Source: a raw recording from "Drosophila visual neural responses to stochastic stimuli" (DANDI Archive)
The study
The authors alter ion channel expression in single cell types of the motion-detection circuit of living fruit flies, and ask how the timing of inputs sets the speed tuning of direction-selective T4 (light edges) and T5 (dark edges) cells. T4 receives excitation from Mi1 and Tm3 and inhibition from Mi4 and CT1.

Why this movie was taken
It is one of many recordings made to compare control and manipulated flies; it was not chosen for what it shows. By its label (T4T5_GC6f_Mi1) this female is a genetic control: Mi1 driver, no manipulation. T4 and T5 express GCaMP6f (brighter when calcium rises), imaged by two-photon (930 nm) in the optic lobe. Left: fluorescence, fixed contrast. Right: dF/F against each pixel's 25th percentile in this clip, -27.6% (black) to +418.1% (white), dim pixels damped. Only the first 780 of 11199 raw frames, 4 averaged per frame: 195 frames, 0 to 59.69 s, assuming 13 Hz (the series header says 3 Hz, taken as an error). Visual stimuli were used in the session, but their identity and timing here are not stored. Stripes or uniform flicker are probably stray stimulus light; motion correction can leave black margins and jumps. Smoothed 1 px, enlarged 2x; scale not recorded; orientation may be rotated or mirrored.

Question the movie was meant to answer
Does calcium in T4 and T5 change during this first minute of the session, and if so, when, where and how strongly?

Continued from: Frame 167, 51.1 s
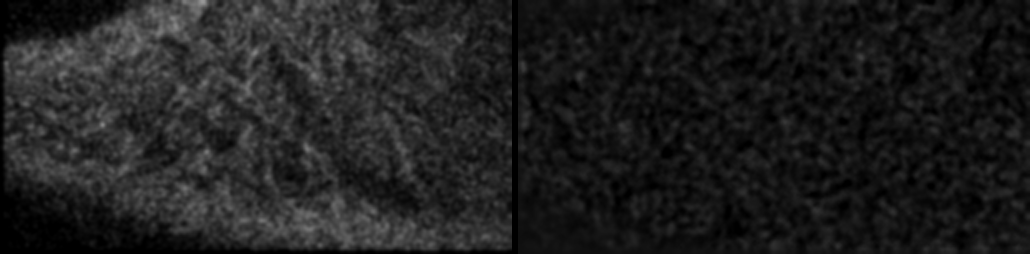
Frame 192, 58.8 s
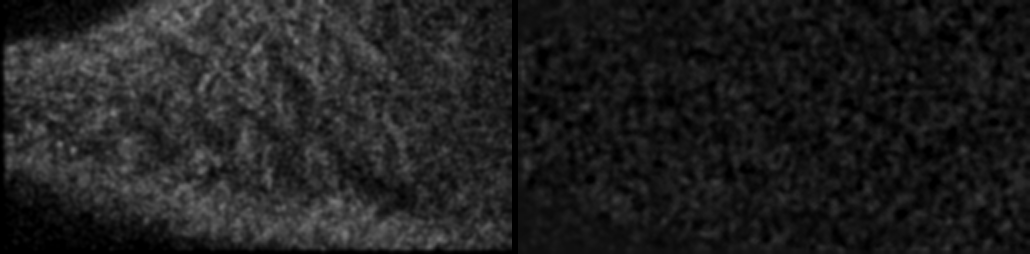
T4 and T5 stay near resting calcium to 58.8 s. Neither the marginal band nor the neurites above it gain a response above the dF/F grain. A few faint specks toward the tapered end at 54.8 s are gone at the next moment, too weak and brief to call calcium entry. At 58.2–58.5 s a very faint haze, about 10–15% dF/F, appears near the lower margin toward the tapered end and fades by 59 s. It is less than half the rise at 9.2–9.8 s in a similar place, and at the limit of what can be separated from noise and stray light.

Small bright spots near the lower margin at the tapered end persist from about 56 to 58.8 s without a dF/F rise, so they are probably boutons or neurite cross-sections brought into focus.

Stray light stays low until about 57 s and then begins to climb, as it did near 9 s. A screen that was probably dark and still explains the silence better than tired or unresponsive cells.

Over nearly the whole minute, then, these control cells were mostly silent, with two strong waves of about three seconds (from about 12 and 32 s) running in opposite directions, plus weaker local rises. That sparse, sequential activity fits motion detectors driven by passing edges.

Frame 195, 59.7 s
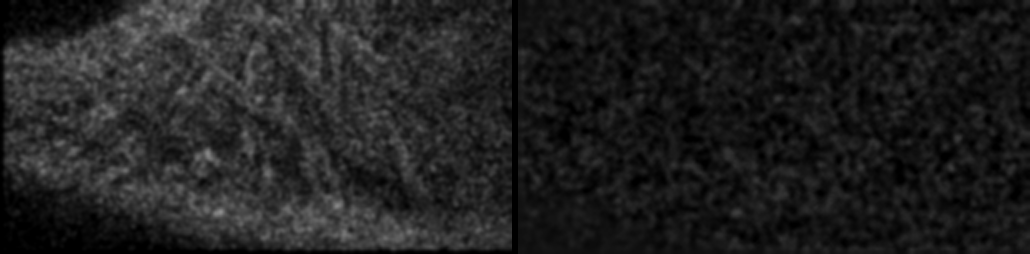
T4 and T5 end the clip near resting calcium. No group of processes gains GCaMP6f signal between 58.8 and 59.7 s, and the dF/F specks, including those at the broad end, do not persist in place. The branched oblique neurites near the centre are sharply outlined by 59.7 s while the small bright spots at the tapered end fade, again without any dF/F change. A slight focal shift therefore explains both better than calcium entry or loss.

Calcium has now stayed near baseline for about 20 seconds since the weak response near 38 s, so these cells show no sign of slow, delayed activity after the waves. Because dF/F is measured against each pixel's own low values, a steady calcium level would be hidden. "Rest" here means the absence of transients, not proof of zero activity. Stray light is probably rising again as the clip closes. The first wave began about three seconds after such a rise started, so a third edge may be under way without having reached these receptive fields; without the stimulus record this remains a guess.

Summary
T4 and T5 neurons compare inputs offset in space and time, so an edge moving the preferred way depolarises them and, as known from other work, opens voltage-gated calcium channels. In this control fly, GCaMP6f showed mostly resting calcium, interrupted by two travelling responses. From 12.0 s, calcium rose in the marginal band at the broad end, moved toward the tapered end, and returned almost to rest by 15.4 s. A weaker response began by 32.6 s at the tapered end, ran the opposite way, and was nearly gone by 35.7 s. Processes behind each front dimmed as new ones were recruited, which fits retinotopic columns depolarising in turn under a passing edge, with pumps and exchangers probably clearing calcium afterwards. Weak local rises came at 0.3–0.6, 9.2–9.8 and 36.9–39.7 s. A brief change at 18.5–18.8 s was probably brain movement. No clear response followed 41 s. The band is probably T4 dendrites in medulla layer 10, with axons entering the second optic chiasm above it.

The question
Yes, calcium changes, and the movie answers when and where within this plane clearly, but how strongly only partly. Low dF/F at 0.0 and 59.7 s brackets the responses. The first wave exceeds the top of the scale (418%) from 12.6 to 13.8 s, so its true peak is hidden; averaged across the band it reaches about 270%. The second averages at most about 175%, and survives only at the broad end by 34.8 s. Small focal shifts and damping of dim pixels affect these values. Stray light in unlabelled areas rose from about 9 and 32 s and fell from about 20 and 46 s, in step with other control flies. Both waves came as it rose and none as it fell, which points to T4 driven by light edges. The stimulus is inferred, and direction and speed tuning cannot be read.

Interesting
First, two waves cross the same band in opposite orders, at speeds within about 25%: almost all of the band active in the second wave was also active in the first. Intermingled dendrites of oppositely tuned subtypes explain this best; one subtype driven by oblique motion remains possible. Subtype-specific GCaMP drivers with edges in known directions would test it.

Second, some upper neurites approach 100% dF/F in the first wave, lagging the band, yet stay at rest in the second. They are probably axons of cells preferring the first direction, running obliquely from the last dendrites recruited. I am fairly sure of the selectivity, less so of its source, because focus shifts. Sparse labelling and volumetric imaging could trace them.

Third, a weak rise near the tapered end came about three seconds before the first wave peaked at the broad end, and another about three seconds after the second did, as if a group saw space beyond. The timing is neatly mirrored, but the two rises differ in duration and only partly overlap, so confidence is modest. Repeating opposite sweeps with recorded timing would show whether the order holds.

